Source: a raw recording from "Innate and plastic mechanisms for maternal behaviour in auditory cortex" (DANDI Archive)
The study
Pup-naive virgin females can learn to retrieve isolated pups while co-housed with a mother and litter. The authors imaged calcium in excitatory or inhibitory neurons of the auditory cortex while playing pure tones, recorded pup calls and calls morphed in tempo, to ask how much of the cortex's sensitivity to pup calls is innate and how experience and oxytocin shape it.

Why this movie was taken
It is one of many recordings, made to measure responses to pure tones in half-octave steps. It shows auditory cortex in vivo in female C57BL/6 mouse EV56 (NV56 in one metadata line); her pup experience is not described. Two-photon imaging of a calcium indicator (type not recorded) in excitatory neurons; a cell brightens as calcium rises with firing. One grey panel, about 3.9 frames per second, 59.14 s, taken from raw frames 985-1218 of 1450. Each frame is a running mean of 3 frames (0.8 s), lightly smoothed, which blurs fast onsets. Contrast is fixed (gamma 0.7); motion and bleaching are not corrected, so shifts may be movement. Scale, depth and sound times are not recorded, so no brightening can be tied to a particular tone. The clip was not chosen for its content and may be uneventful.

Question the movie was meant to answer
Do excitatory neurons in this field change in brightness while tones are played, and if so which ones, when and for how long?

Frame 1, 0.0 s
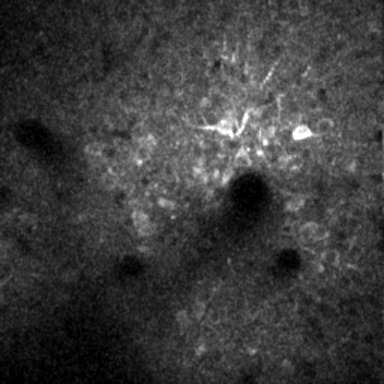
This is a patch of auditory cortex in a living mouse, where excitatory neurons combine thalamic and local cortical input and fire when a sound suits their tuning. Each spike opens voltage-gated calcium channels, and the indicator reports the calcium that enters. In mouse auditory cortex, tone responses are typically sparse and variable from trial to trial, with neighbours often preferring different frequencies, so the recording asks which of these cells brighten, and for how long.

At the start, most labelled neurons are dim. Several somata appear as faint rings around darker centres, as expected when indicator fills the cytoplasm but is kept out of the nucleus, and they sit in a hazy neuropil of fine dendrites and axons. Two cells stand out: one with thick, bright processes, probably dendrites, and a compact soma to its side that is bright nearly throughout. Either could be active now, or could simply carry more indicator or have high resting calcium; one frame cannot separate these. Beaded segments nearby are probably thin stretches of dendrite or axon crossing the plane. The round dark gaps are probably blood vessels, which exclude the indicator and shade tissue below, so neurons around them may be under-reported. This frame is the baseline for judging later changes.

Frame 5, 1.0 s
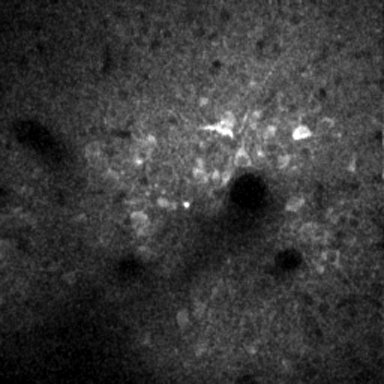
The tissue has probably shifted slightly in depth, as brain movement in an awake or breathing animal can cause, so these changes should not be read simply as firing. Within a second the beaded process, the bright oblique branch and several fine neurites fade together, while other somata become fuller or clearer and a compact bright spot emerges beside the large vessel's shadow. Opposite changes in many unrelated structures fit a new optical section better than calcium clearing alone. Most somata keep their outlines, however, so the shift is small, and some of the neurite fading could be calcium falling in active dendrites or axons. The spot is probably a neurite cut end-on or a bright inclusion, though local calcium entry cannot be excluded.

The branched cell stays bright, while the bright soma to its side loses about a tenth of its brightness, too little to tell clearance from movement. Above the vessel, a triangular soma with a dark nucleus now shows a process rising from its apex, the form of a pyramidal neuron. The fading oblique branch lies near that process, so my earlier assignment of it to the neighbouring bright cell is uncertain.

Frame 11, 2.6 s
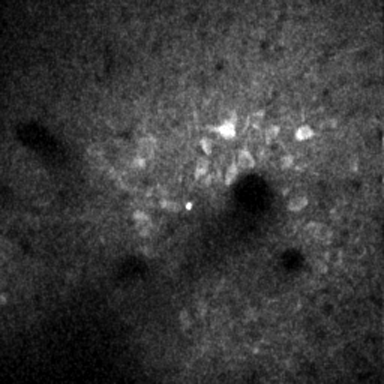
The tissue moves again, so the apparent change in this group of neurons is mostly a change in which parts of them are sampled. The cells hold steady until about 1.5 s. Over roughly the next half second the vessel shadows and somata drift together in the same direction, and because vessels carry no indicator, their drift cannot be a calcium signal.

As the section changes, the branched neuron's long process fades while a compact, bright body fills in where its branches met, supporting the idea that they were dendrites leaving a soma. The pyramidal-shaped cell loses its apical process and broadens into a ring, and an elongated soma becomes clearer beside it. A wedge-shaped soma emerges below the branched cell from about 2.0 s and persists. It could be firing, but its timing with the shift makes exposure more likely.

The compact spot by the vessel stays bright throughout, which favours a stable inclusion or neurite over a brief calcium event.

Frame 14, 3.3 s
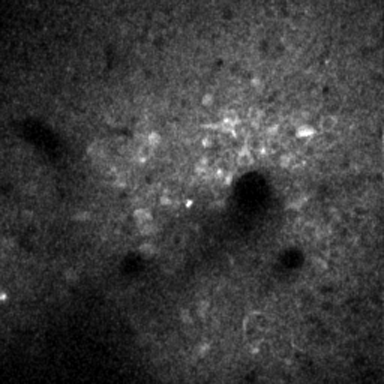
The plane through these neurons is moving again, probably partway back toward the section seen near 1 s, so the changes mostly reflect anatomy rather than firing. The branched cell's filled body fades steadily from 2.6 s, leaving its sideways process, a short lower branch and a bright point at their junction. At the same time the pyramidal cell narrows from a broad ring to a triangle and regains its apical process. Calcium clearing could dim a soma, but it would not reshape its neighbours or bring out new ones, such as the faint rounded soma above the branched cell and the thin curved neurite far below the vessel.

The wedge-shaped soma shrinks to a small spot as the section changes, which strengthens the case that exposure, not spiking, made it appear. The brightest cell to the side flattens but stays bright, again without a clear response. The compact spot becomes two-lobed, perhaps two adjoining neurite pieces or one averaged over two positions.

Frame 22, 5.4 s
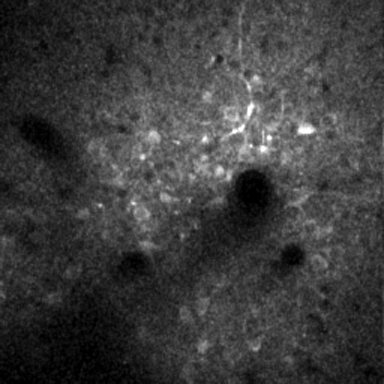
The neurons pass through two phases here, a slow drift in depth and then an abrupt jump, so the striking new process is more likely exposed than firing. From 3.3 to 4.6 s the branched cell's processes fade, and the rounded soma above it resolves into a ring around a dark nucleus. The compact spot and the curved neurite also fade; the spot's loss weakens my case for a stable inclusion, though a small inclusion could simply leave the plane.

Between 4.6 and 5.1 s a thick process lights up past the ring-shaped soma, with a thin continuation far beyond it. It is probably a dendrite, perhaps the oblique branch seen at the start. A calcium event along it could rise this fast, but unrelated fine neurites and puncta appear at the same time, while the vessel shadows barely move sideways, which fits a jump mainly in depth. Activity in the dendrite remains possible. The brightest cell still shows no clear response.

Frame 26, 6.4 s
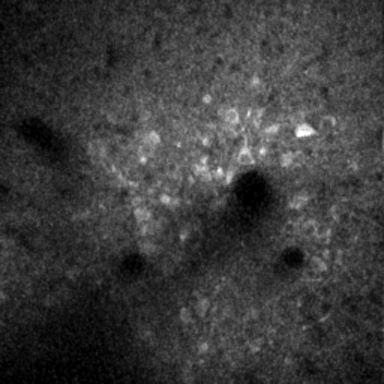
The tissue is most likely moving back in depth, toward the section seen near 1 and 3.3 s, so these neurons again show changed anatomy rather than clear firing. They hold nearly steady until 5.6 s. By 5.9 s the thick process has lost its thin far continuation and much of its brightness, and by 6.4 s only a short piece remains. Over the same frames the pyramidal cell regains its triangular body, dark nucleus and apical process, the ring-shaped soma sharpens, an elongated soma emerges beside them, and the curved neurite far below the vessel returns.

Falling calcium could dim a dendrite this quickly, but it would not restore this familiar set of unrelated structures, which strengthens the exposure reading of the thick process. The pyramidal cell's apical process points toward the remaining piece, so the two may be continuous, though they could simply cross at different depths. The brightest cell broadens into a wedge but stays similarly bright, again without a clear response.

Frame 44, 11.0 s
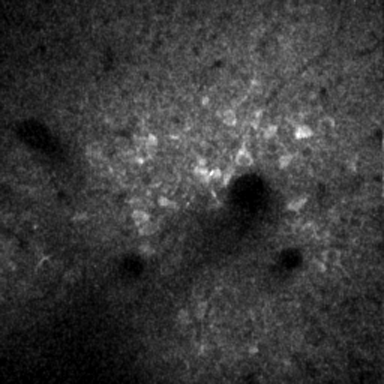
A flattened neuron to the left of the large vessel probably fires here, the best candidate for activity so far. It is barely visible at 6.7 s; by 7.2 s its cytoplasm forms a clear ring around a dark nucleus, with a short process at one end, and it roughly doubles in brightness by 7.7 s before fading to half by 8.2 s. The pyramidal cell and the other somata keep nearly the same section from 6.4 to 8.7 s, so calcium entry during spikes explains this better than exposure. The surrounding neuropil also brightens across the whole field, peaking near 7.4 s, so many axons and dendrites may be active together, although a common effect of movement is possible.

From 8.7 s the pyramidal cell gradually opens into a rounded ring and its apical process shortens, as the section drifts slowly. The brightest cell gains a little brightness with the neuropil wave and loses it between 10.0 and 11.0 s, too close to this drift to be read as calcium. By 11.0 s a beaded process left of the pyramidal cell and a short neurite below it are brightening together; they could be dendrite filling with calcium or coming into the plane.

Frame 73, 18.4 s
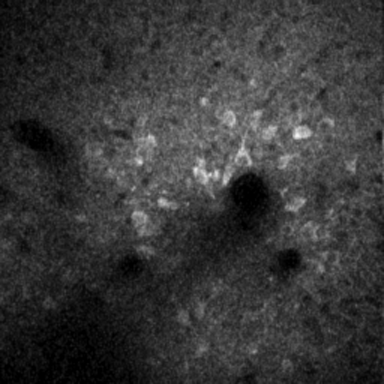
The beaded process just left of the pyramidal cell gives the clearest signal of this interval, and it brightens twice. It and the short neurite below it peak near 11.5 s, fall back by 12.5 s, and peak again near 16.6 s, about 1.7 times as bright as at rest, before fading to half by 17.9 s. The pyramidal cell, lying right beside it, barely changes in brightness. Spikes invading a dendrite from a soma outside the plane, or strong local synaptic input, could admit calcium in this way. Most somata keep their outlines, and the same segments light up both times, so calcium is a better explanation than a change of section, although a very small depth shift could add to it.

The branched cell above stays dim throughout. The other neurons mostly show small movements of the plane. The curved neurite far from the vessel is gone by 12.3 s, when a spot appears beside the pyramidal cell, itself gone by 13.6 s. The pyramidal cell's apical process is long at 15.9 s, short at 17.2 s and long again at 18.4 s. The brightest cell rises modestly near 15.9 s, showing a bright rim around a dimmer centre, probably its nucleus; firing is possible.

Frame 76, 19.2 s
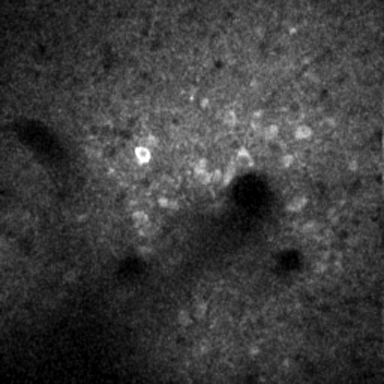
A neuron well to the left of the large vessel is very probably firing a burst of spikes, the strongest evidence of activity so far. At 18.4 s it is a faint outline with a brighter spot on its lower edge. By 18.7 s its cytoplasm forms a clear ring around a dark nucleus, and by 19.2 s that ring outshines every other cell. A sudden calcium jump could produce this stepwise climb, because the three-frame averaging spreads it over about 0.8 s. The dark centre fits indicator excluded from the nucleus.

The pyramidal cell's apical process shortens and the ring-shaped soma above blurs, so the plane moves slightly, but most cells keep their outlines and exposure alone poorly explains such intense brightening in one soma already faintly visible. No neighbouring soma shows a matching rise, consistent with sparse firing, but the neuropil above and around the active cell starts to brighten as well. Many fine axons and dendrites may therefore be active at the same time. Whether a tone drove it or it fired spontaneously cannot be told.

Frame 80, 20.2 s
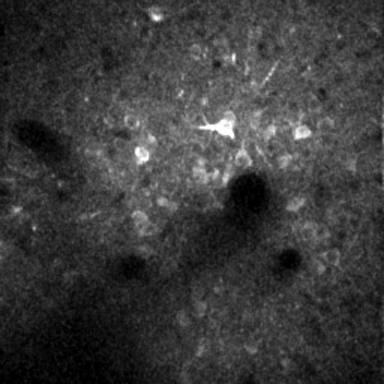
Several neurons are now active close together, while the first burst begins to decline. The active neuron's ring peaks near 19.5 s, about 2.5 times its resting brightness, then dims and turns uneven by 20.2 s. Pumps clearing calcium from the cytoplasm, and slow release by the indicator, could explain this lingering signal.

As it fades, the branched cell rises from near invisibility: its tapering process appears at 19.7 s and its body is intensely bright by 20.2 s. A cell near the field's edge above flares fivefold, peaking near 20.0 s, and a beaded neurite, distant ring-shaped somata and scattered puncta emerge too. The surrounding neuropil is brighter by about a fifth in the upper and left parts of the field but hardly changed at the right and below, which argues against a uniform change in illumination. The pyramidal cell and most other somata keep their outlines, so this looks more like a brief rise in network activity than a large change of depth. Some movement is still likely, since the pyramidal cell's apical process returns, and it may have exposed some of the fine neurites. A sound, a movement of the mouse or spontaneous activity could each drive such a wave.

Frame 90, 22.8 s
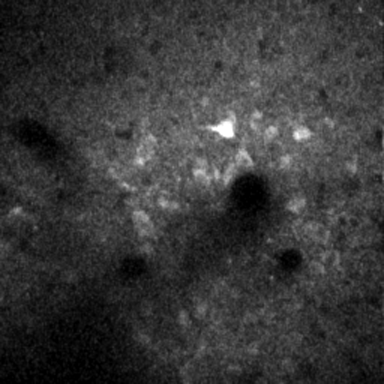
The burst-firing neuron left of the large vessel is probably returning toward resting calcium as pumps clear the ion and the indicator releases it. Its ring falls to half of its rise by 20.7 s and is near its neighbours' brightness by about 21.5 s, so the whole signal lasted roughly 3 s. The bright cell near the field's edge falls to half by 21.0 s, on nearly the same time course, which suggests that it fired too and is clearing calcium in parallel. The pyramidal cell keeps its dark nucleus and apical process until 22.3 s, so a changing section is not needed to explain either decline.

The branched cell instead stays intensely bright throughout. At 6.4 and 18.4 s the pyramidal cell also showed a long apical process, yet the branched cell was dim, so raised calcium is the likelier cause. Repeated firing could sustain it. The brightest part of the body reaches the display limit, so a partial decline could be hidden.

Between 22.3 and 22.8 s the plane shifts abruptly: the branched cell's process shortens and the pyramidal cell's apical process fades together. The cell's body remains bright through this movement.

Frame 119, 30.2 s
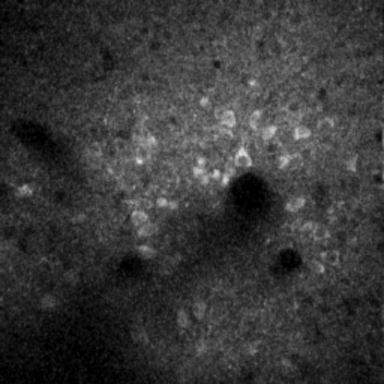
Three neurons change their calcium in overlapping sequence. First the branched cell dims step by step from 23.3 to 24.6 s without changing shape, as expected if firing stops and calcium is cleared. Meanwhile the flattened soma left of the large vessel flares more than threefold, peaking near 24.8 s with a process extending from one end; by 26.6 s it has largely fallen back. This is probably the neuron that formed a ring at 7.2-7.9 s, since it has the same shape and the same end process, so it appears to have fired twice. Next the soma beside the smaller vessel below flares about threefold with a thin side process, peaks near 26.9 s, and fades gradually to 30.2 s. Whether tones drove any of these cells is unknown.

The branched cell brightens again between 25.6 and 26.4 s, holds until about 27.9 s, then fades to a faint shape by 28.9 s, when the ring-shaped soma above it is clear again. Its process and lower branch brighten with its body while neighbouring cells hold their outlines, so a second period of firing explains this better than depth. Brief shifts near 23 and 27.6 s blur the field but do not last. The pyramidal cell's apical process extends obliquely far past its apex at 28.9 s and shortens by 30.2 s.

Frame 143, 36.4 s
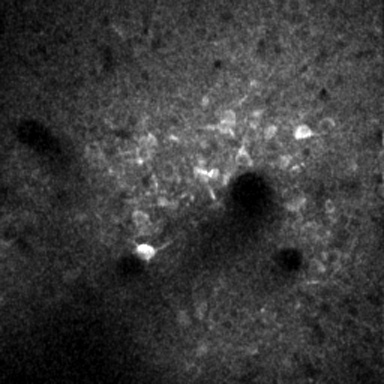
The neuron beside the smaller vessel on the left very probably fires a second burst, since its soma and side process had already flared together at 26.6 s. It stays dim from 30.2 to 35.3 s, then by 36.4 s its soma is about five times as bright and outshines every other cell, with thin processes, probably dendrites, on both sides. Spikes admitting calcium to soma and dendrites would explain this. The field blurs briefly near 35 s, but by 36.4 s the other somata have regained the outlines they had before, so exposure poorly explains so large a rise in a soma that was already visible.

Other structures brighten with it. The beaded process left of the pyramidal cell and the short neurite below it light up in the same segments as near 11.5 and 16.6 s, the branched cell's sideways process and lower branch return more weakly, and the bright soma well to the right rises by about half with a thin process, after a modest rise at 34.3 s. Fine neurites appear across the tissue. Shared firing, perhaps to a sound or during a movement, is the simpler reading, although a small depth change may contribute.

Before this, the pyramidal cell only sharpens and blurs with small movements, and short neurites pass through near 33.3 s, so the field was otherwise quiet.

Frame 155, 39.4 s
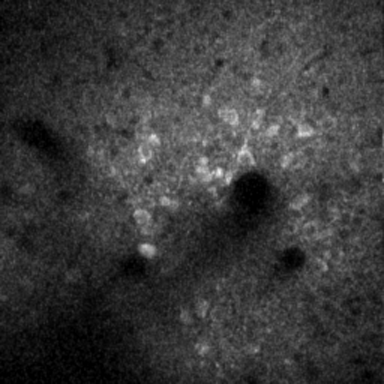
The neuron beside the smaller vessel on the left is very probably clearing calcium after its second burst. Its soma stays intense to 36.9 s, falls to half of its rise by 38.4 s, and at 39.4 s is still about twice as bright as at rest. The rounded soma just above it changes little, so drift alone poorly explains the decline. Pumping and slow indicator unbinding could give this tail, which is slower than that of the first burst-firing cell, perhaps because more spikes brought in more calcium. Its side process fades sooner, by 37.4 s. Thin dendrites can clear calcium faster than a soma, but this one may simply have left the plane.

The bright soma right of the pyramidal cell also fades gradually, and the beaded process with its lower neurite falls to half by about 37.4 s. Most somata keep their outlines to 38 s while these structures and the fine neurites dim, which favours calcium clearance after a shared period of activity. By 39.4 s, however, the right-hand soma has become a wedge as the pyramidal cell's base opens and a ring-shaped soma sharpens to the left, so a new section then contributes. No new burst is evident.

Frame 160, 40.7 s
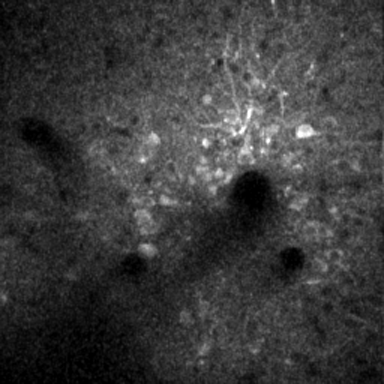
The neurons pass through another abrupt change of section, so the branched arbor that lights up is more likely exposed than freshly active. Until 40.2 s the pyramidal cell only sharpens and its apical process lengthens. By 40.5 s a thick oblique process appears above it, and by 40.7 s several thin, probably dendritic branches join it. Fine neurites and puncta also emerge far away, including beside the lower-right vessel, which favours new depth; a dendritic calcium rise on top remains possible. The thick process bends toward the branched cell's junction, weakening my suggested continuity with the pyramidal cell's apical process, though the two overlap.

The bright soma to the right is a better candidate for firing: it brightens by 40.2 s, before most neurites appear, and keeps rising to 40.7 s. Its new thin side process shows that exposure contributes. The neuron beside the smaller left vessel keeps dimming, consistent with continued calcium clearance after its burst.

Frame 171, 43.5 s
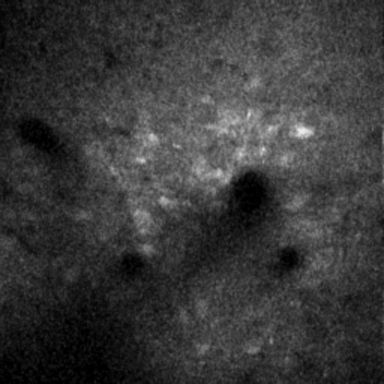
The neurons mostly pass through further changes of section, ending in a fast brain movement that hides any firing. By 41.2 s the branched cell's body fills in between its sideways process and the thick oblique process, while the fine branches above fade and are mostly gone by 41.7 s. Unrelated neurites fade with them, supporting the exposure reading. The pyramidal cell blurs at 41.2 s, then regains its dark nucleus and, by 43.0 s, an apical process rising toward the thick one, so which cell owns that process stays unresolved.

The bright soma to the right stays bright to 43.0 s, without the decay seen after the earlier bursts. Sustained firing is possible, but exposure or abundant indicator now seems likelier than I suggested. The neuron beside the smaller left vessel has dimmed to near its neighbours by 41.7 s, probably completing calcium clearance, with drift contributing.

At 43.5 s nearly all cells lose their outlines together, as expected when averaged frames straddle movement, so this fading is not silencing.

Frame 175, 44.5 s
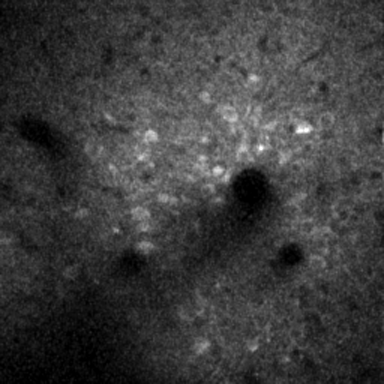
The neurons are becoming sharp again as the fast movement ends, and none shows a convincing new burst. Outlines stay smeared to 44.0 s, then many separated somata sharpen together by 44.3 s. Thin dark channels far above the large vessel, probably capillaries, sharpen too; they contain no indicator, so restored focus explains this better than a shared calcium rise. This supports reading the 43.5 s fading as movement, not silencing.

The brain has not returned to its earlier position, however. Many cells have different outlines from those seen before the movement, and the section is among the most displaced of the recording so far. The pyramidal cell briefly shows a forked base and a stem rising toward a short, bright neurite at 44.3 s. By 44.5 s both have faded while the ring-shaped soma above becomes clearer, so the plane is still shifting in depth. A small soma at the vessel's edge stands out from 44.3 s, but it was already present as a blur, so firing is unproven. A bright spot to the right of the pyramidal cell's apex, probably a neurite cut end-on, regains its brightness. The bright soma to the right flattens but stays bright, without a clear response.

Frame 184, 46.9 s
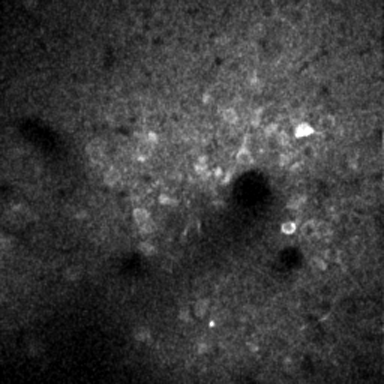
A neuron between the large vessel and the lower-right vessel is probably firing. Its soma is not distinct at 45.3 s, appears as a faint ring at 45.6 s, and then brightens, unevenly, into an intense, closed ring around a dark nucleus by 46.9 s. A depth change probably first exposes it, but from 46.1 s the pyramidal cell keeps its triangular body, dark nucleus and apical process while the ring keeps brightening. Calcium entering the cytoplasm during spikes explains that later rise better than drift alone, though the decay has not yet been seen.

The neuropil also brightens across the field, most strongly above and to the left, peaking near 45.3 s. Because the section is far from its usual position then, this cannot be assigned to activity. Other cells mainly show the changing section. Short neurites right of the large vessel vanish by 46.1 s, when two others below-left of it peak before fading. The bright soma to the right fills from a flat strip into a wedge and gains brightness; changing shape makes exposure likely, with firing possible. A point far below the vessel appears by 46.1 s and persists, probably a neurite cut end-on. The spot to the right of the pyramidal cell fades as the section returns.

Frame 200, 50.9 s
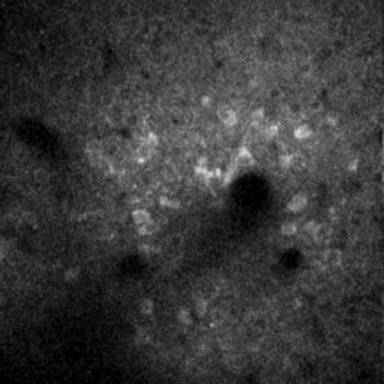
The ring-shaped neuron between the large and lower-right vessels very probably held raised calcium for several seconds and then cleared it. Its ring peaks near 47.1 s at about four times its earlier brightness, dims by 48.1 s, is bright again from 48.9 to 50.2 s, then falls by about half to 50.9 s. By 48.9 s the pyramidal cell and most other somata have regained the outlines they had in the quieter part of the recording, when this soma was not visible. Exposure therefore cannot easily account for its brightness, and two periods of spiking are likely. Movement may still deepen both drops: the first coincides with brightening of the point far below, and the second ends as the pyramidal cell blurs.

The bright soma to the right dims gradually throughout, with no rebound when the ring recovers. Calcium clearance after firing could give this slow decline, though its thin process goes and its outline rounds, so drift contributes.

Left of the pyramidal cell, the beaded process and the short neurite below it brighten again, rising by 48.4 s, peaking near 49.7 s and weakening by 50.9 s. The same segments lit up near 11.5, 16.6 and 36.6 s, so repeated calcium entry into one dendrite is more likely than chance exposure.

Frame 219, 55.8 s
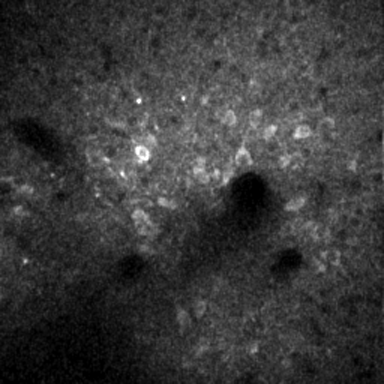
A neuron well to the left of the large vessel very probably fires a burst, and it is probably the cell that fired near 19 s, since it again starts as a faint outline with a brighter spot on its lower edge. That outline only sharpens and blurs from 50.9 to 55.0 s; by 55.8 s its cytoplasm is an intense closed ring around a dark nucleus, outshining every other cell. The pyramidal cell keeps its triangular body and dark nucleus between those last two times, so calcium entry during spikes explains the jump better than a large depth change. A second burst would show that this cell's activity recurs, though not that tones drive it.

Bright puncta above the active cell, beaded segments beside it and neurites farther left appear with the ring. The neuropil at the left of the field brightens by about a fifth at the same time, while that at the centre and right hardly changes. Active axons and dendrites close to the firing cell could do this, although a small shift may expose some of the puncta.

Earlier, fine neurites near the pyramidal cell peak at 51.7 s and fade as it sharpens, probably drift. The ring-shaped neuron between the vessels does not recover.

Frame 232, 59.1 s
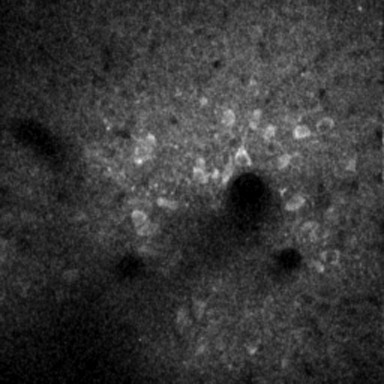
The neuron well to the left of the large vessel is very probably clearing calcium after its burst. Its ring is most intense near 56.3 s, at about 2.5 times rest, falls to half of its rise by 57.6 s, and by 58.1 to 59.1 s it is again a faint outline with a brighter spot on its lower edge. The pyramidal cell keeps its triangular body and dark nucleus, and the adjoining soma changes little, so drift cannot easily explain the decline. The signal matches the event near 19 s in size and time course, strengthening the case that one cell fired twice.

The puncta above it and the beaded segments beside it fade mostly by 57.3 s, as do more distant neurites and a far spot. Because the somata keep their outlines, these may be active axons and dendrites clearing calcium faster than the soma, though a very small shift could help.

Across the clip, the clearest activity is therefore sparse bursts lasting about 3 s or more, twice each in this neuron, the flattened soma and the one beside the smaller left vessel, with the branched cell and the beaded process also active repeatedly. The neuropil tends to brighten about every 5 s, as evenly spaced sounds could cause, but the somatic bursts do not keep one phase of that rhythm. Without sound times, none can be called tone-driven.

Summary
Excitatory neurons of auditory cortex combine thalamic and local input. When they spike, calcium enters and brightens the indicator, and pumps then clear it. Here most somata stayed dim and a few brightened strongly, several of them more than once. A neuron well to the left of the large vessel rose to about 2.5 times rest at 19.5 s and, or a cell indistinguishable from it, again at 56.3 s. A flattened soma nearby doubled at 7.7 s and more than tripled at 24.8 s. A neuron beside the smaller left vessel flared threefold at 26.9 s and fivefold at 36.6 s. A beaded process left of the pyramidal cell, probably a dendrite, brightened in the same segments near 11.5, 16.6, 36.6 and 49.7 s. The branched cell was intensely bright at the start, at 20.0-23.8 s and at 26.1-28.2 s, dimming between these without changing shape.

Movement through the imaging plane caused many other changes, chiefly at 2-6 s, around 40-42 s and from 43.5 to about 47 s, when the fast blur ended by 44.3 s but the section stayed displaced. From about 10 to 38 s and after 48 s most somata kept the same outlines, apart from brief shifts.

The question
The movie answers this partly. Some excitatory neurons very probably do brighten through firing. The neuron well to the left did so at 18.7-21.5 s and 55.3-58.1 s, the flattened soma at 7.2-8.2 s and 24.1-26.6 s, and the one beside the smaller left vessel from 26.1 to about 29 s and from 36 to about 41 s. Signals fell to half within about 0.5-2 s of their peaks, although averaging and indicator kinetics limit that estimate. The branched cell and the ring between the vessels (45.6-51 s) probably fired too; the bright soma to the right is uncertain because its outline changed. Without sound times, no brightening can be called a tone response, and apparently quiet cells may have responded weakly or left the plane.

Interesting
1. The neuropil brightens about every 5.1 s, by 5-20% in most cycles, with brightening uneven across the field. A rhythm near 5.1 s also appears in three other recordings of the dataset, including one from the same mouse with different sounds, though in one of them a 6.3 s rhythm is stronger. Evenly spaced sounds could drive it, either through tone responses or through small movements; a periodic feature of the apparatus is possible. The bursts of single cells do not keep one phase of this rhythm, as expected if different tones suit different cells or if some firing is spontaneous. I am fairly confident of the rhythm but not of its cause. Aligning motion-corrected traces to the tone log, with silent periods as controls, would test it.

2. The branched cell's body is intensely bright at 22.8 s with no visible nucleus, yet it can dim and recover while keeping its shape, so a fixed excess of indicator alone does not explain it. Sustained firing fits best. Indicator can also enter the nucleus when expression is heavy (PMC5904127), and the display limit may hide a nucleus. I have moderate confidence in changing calcium and low confidence about the nucleus. A z-stack with a static structural marker, then nuclear staining, would separate these.

3. Abrupt plane shifts, strongest at 43.5 s, may mark movements of the mouse. In other work, pure tones trigger whisking accompanied by small body twitches, and locomotion reduces tone responses while raising ongoing activity (PMC13326863, PMC10499203), so sound, movement and firing could be linked here. The displacement is clear, but its link to behaviour is a guess. Face and running recordings with volumetric imaging would test it.

